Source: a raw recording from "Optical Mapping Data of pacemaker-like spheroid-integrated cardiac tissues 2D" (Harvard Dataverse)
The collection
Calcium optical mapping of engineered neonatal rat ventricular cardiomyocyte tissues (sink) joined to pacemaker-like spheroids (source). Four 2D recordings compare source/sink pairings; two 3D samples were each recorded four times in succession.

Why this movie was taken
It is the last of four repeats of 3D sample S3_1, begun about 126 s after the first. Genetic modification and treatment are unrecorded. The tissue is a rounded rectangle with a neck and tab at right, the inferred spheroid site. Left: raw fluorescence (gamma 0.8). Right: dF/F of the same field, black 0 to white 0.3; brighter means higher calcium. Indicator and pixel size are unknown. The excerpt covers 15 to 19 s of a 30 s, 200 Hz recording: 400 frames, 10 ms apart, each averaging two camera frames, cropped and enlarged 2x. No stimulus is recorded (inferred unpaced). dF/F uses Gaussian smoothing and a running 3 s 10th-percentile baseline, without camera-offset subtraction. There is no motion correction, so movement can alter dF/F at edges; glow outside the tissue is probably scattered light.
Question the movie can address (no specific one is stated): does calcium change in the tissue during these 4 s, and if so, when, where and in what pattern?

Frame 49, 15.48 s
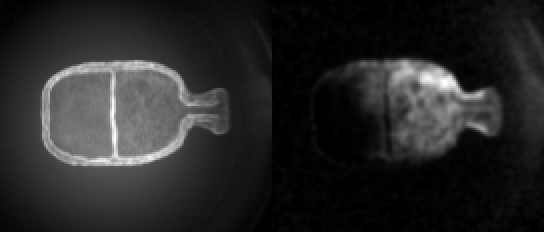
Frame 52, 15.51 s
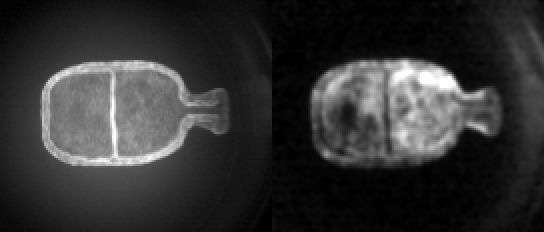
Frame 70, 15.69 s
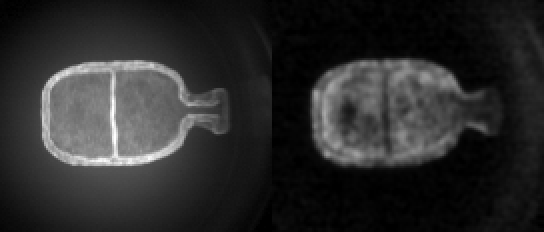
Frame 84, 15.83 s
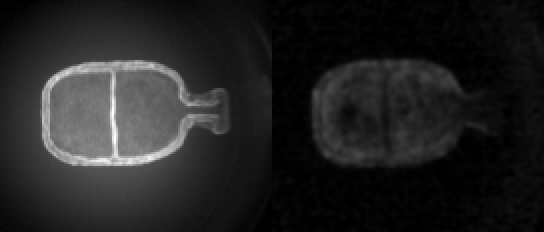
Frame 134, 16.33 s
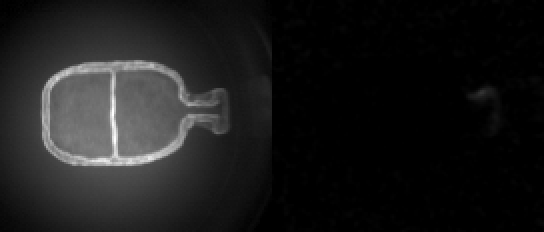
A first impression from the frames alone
A slow, weak calcium foot in the tab's outer bar precedes every beat. Calcium in the bar creeps to only about 1-1.5% dF/F while the muscle and neck are at diastole, and only then does a steep transient start. It shows faintly at 16.25, 17.27 and 18.20 s and is timed in the notes for all four beats. The movement of this beat cannot cause it, because nothing has contracted yet. Late-diastolic calcium release is known in sinoatrial cells and would fit. Two other explanations also fit: weakly coupled cells recruited out of step, or a deep spheroid that fires fully but is diluted by scatter and static fluorescence. The last would imply a hidden source-to-muscle delay of up to about 100 ms. A gradual creep argues somewhat against one synchronous deep transient, which should rise abruptly and then level off.

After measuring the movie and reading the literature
Small tab patches brighten before each engineered heartbeat
Before each of 15 beats recorded from one engineered heart tissue, calcium light rises in the presumed pacemaker tab while the main muscle is still quiet, and one patch there joins in early in only 11 of the 15 beats.

Not testable here: whether the early calcium reflects action potentials, and whether patches ever light without a beat. No voltage, drug or control tissue is available, and only two clean diastolic windows remained for the second test.

What is seen: before 15 of 15 beats, in four recordings of one tissue, calcium rises in the bar of the tab while the muscle is quiet. The bar middle starts about 157 ms and the upper corner 131 ms before muscle capture; the bar is earlier in 15/15 beats at 0.5% dF/F but in only 2/15 at 1%, because the corner climbs faster. The first reader's observation stands, and in the bar middle a gradual creep remains a fair description: a ramp fits as well as a plateau.

That is not the whole foot. The lower corner lights early in 11 of 15 beats and not in 4; a mid-left patch does so in 4, with one borderline case. The lower-corner split survives shifting the ROI, and a plateau fits better than a ramp in 7 of 11 early beats, with 2 undecided and 2 against.

When the lower corner is early, its later peak is lower, 7.9-8.5% against 8.8-9.2%. The deficit holds within recordings (p = 0.009) and in raw data with a local baseline (p = 0.010), though one raw beat overlaps; neighbouring tab regions show no significant deficit. The earlier it lights, the lower the peak. Inference: these cells have partly spent their transient before capture. Weakly coupled groups out of step explain this best, at about 60%. The mid-left deficit is tiny, and local diastolic release remains possible, especially for the bar. The lower corner is not shown to trigger beats: its delay to the upper corner varies 17-88 ms.

Could processing have produced it? Smoothing, running baseline and scaling did not create the foot: it is in the raw panel, absent from background, and the tab does not move. Smoothing does spread light between adjoining ROIs, so small bar-to-corner leads are less secure than the patch split. Two-frame averaging limits timing to 10 ms. Widefield projection hides depth, so a patch may be several cells or a buried group. The excerpts cover 4 s of each 30 s recording, so the 11-of-15 rate may not hold throughout.

The record does not mention it; no source paper was found. The nearest paper opened describes discontinuous cell communities in native sinoatrial tissue; the closest preparation shows averaged maps. New here is the engineered setting and the peak deficit of one patch, in one tissue.

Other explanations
1. Late-diastolic local calcium release (sinoatrial-like calcium clock), 25%. For: BM creeps before 15/15 beats and a ramp fits it as well as a plateau. Against, for LC: patch-wide, present or absent, plateau in 7/11. Not excluded for BM or as the trigger inside patches.

2. Slow or discontinuous conduction from one fixed origin, 7%. For: BM is active early in every beat and could be that origin, with LC and ML as side branches. Against: LC or ML is earliest in 11/15 beats and LC-to-UC delay varies 5-fold.

3. One deep spheroid firing fully but diluted by scatter, 6%. For: low amplitude; a widefield projection cannot resolve depth. Against: one blurred source should give one map, but maps change (leading components 46, 18, 17% of variance) and LC and ML are compact, roughly 6-10 displayed px. Several buried groups would fit the favoured reading.

4. Artefact, 2%. Against: present in raw data, absent in background, no shift, earlier than muscle.

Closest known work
NEAREST OPENED: PMC9780451 (opened). It says, citing Bychkov 2020, that excitation in the sinoatrial centre is discontinuous, made of functional cell communities with different firing patterns and non-firing cells, that some cells' local releases precede transients in neighbours, and that weak coupling is needed. Same: patchy calcium activity before a synchronized exit. Differs: native node and model, not an engineered tab; no peak deficit after early activity in the passages read. Left as new: the pattern in a spheroid-joined engineered tissue, and the smaller later peak of the patch that lit early.

PMC9665107 (Bychkov 2020, the primary paper): tried, not in the open collection, so not read.

PMC13174630 (preprint, opened): heterogeneous local calcium signals between and during global transients in native sinoatrial tissue.

PMC6864514 (opened): closest preparation. TBX18 neonatal rat spheroids drive neighbouring myocytes; averaged isochrones, slower spread in TBX18 spheroids (6.5 vs 10.9 cm/s). No pre-beat foot or beat-varying patches in the passages read.

PMC12477673 (opened): intermittent entrainment of engineered tissue by rabbit heart, delay 89 +/- 50 ms; here the host drives the graft.

PMC3695077, PMC5612473: abstracts only; local releases in single sinoatrial cells.

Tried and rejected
Could not be run: patches without a following beat. The first search was contaminated by decay tails and excerpt edges; the stricter one left only 2 windows per ROI, so it says nothing either way.
Came out against: plateau in BM (0 of 15 decisive); plateau in 2 of 11 LC beats; LC as a fixed-delay trigger.
No significant link: foot size versus preceding interval, any patch; LC onset versus interval, trend only (rho -0.56, p = 0.06).
Motion: none measurable.
Selection: LC and ML were chosen after seeing the foot maps; the peak test used another time window, but several tests were run without correction. The within-recording permutation has few arrangements, so its p of about 0.01 is near its floor.
A decay-phase blob in the muscle was not pursued.

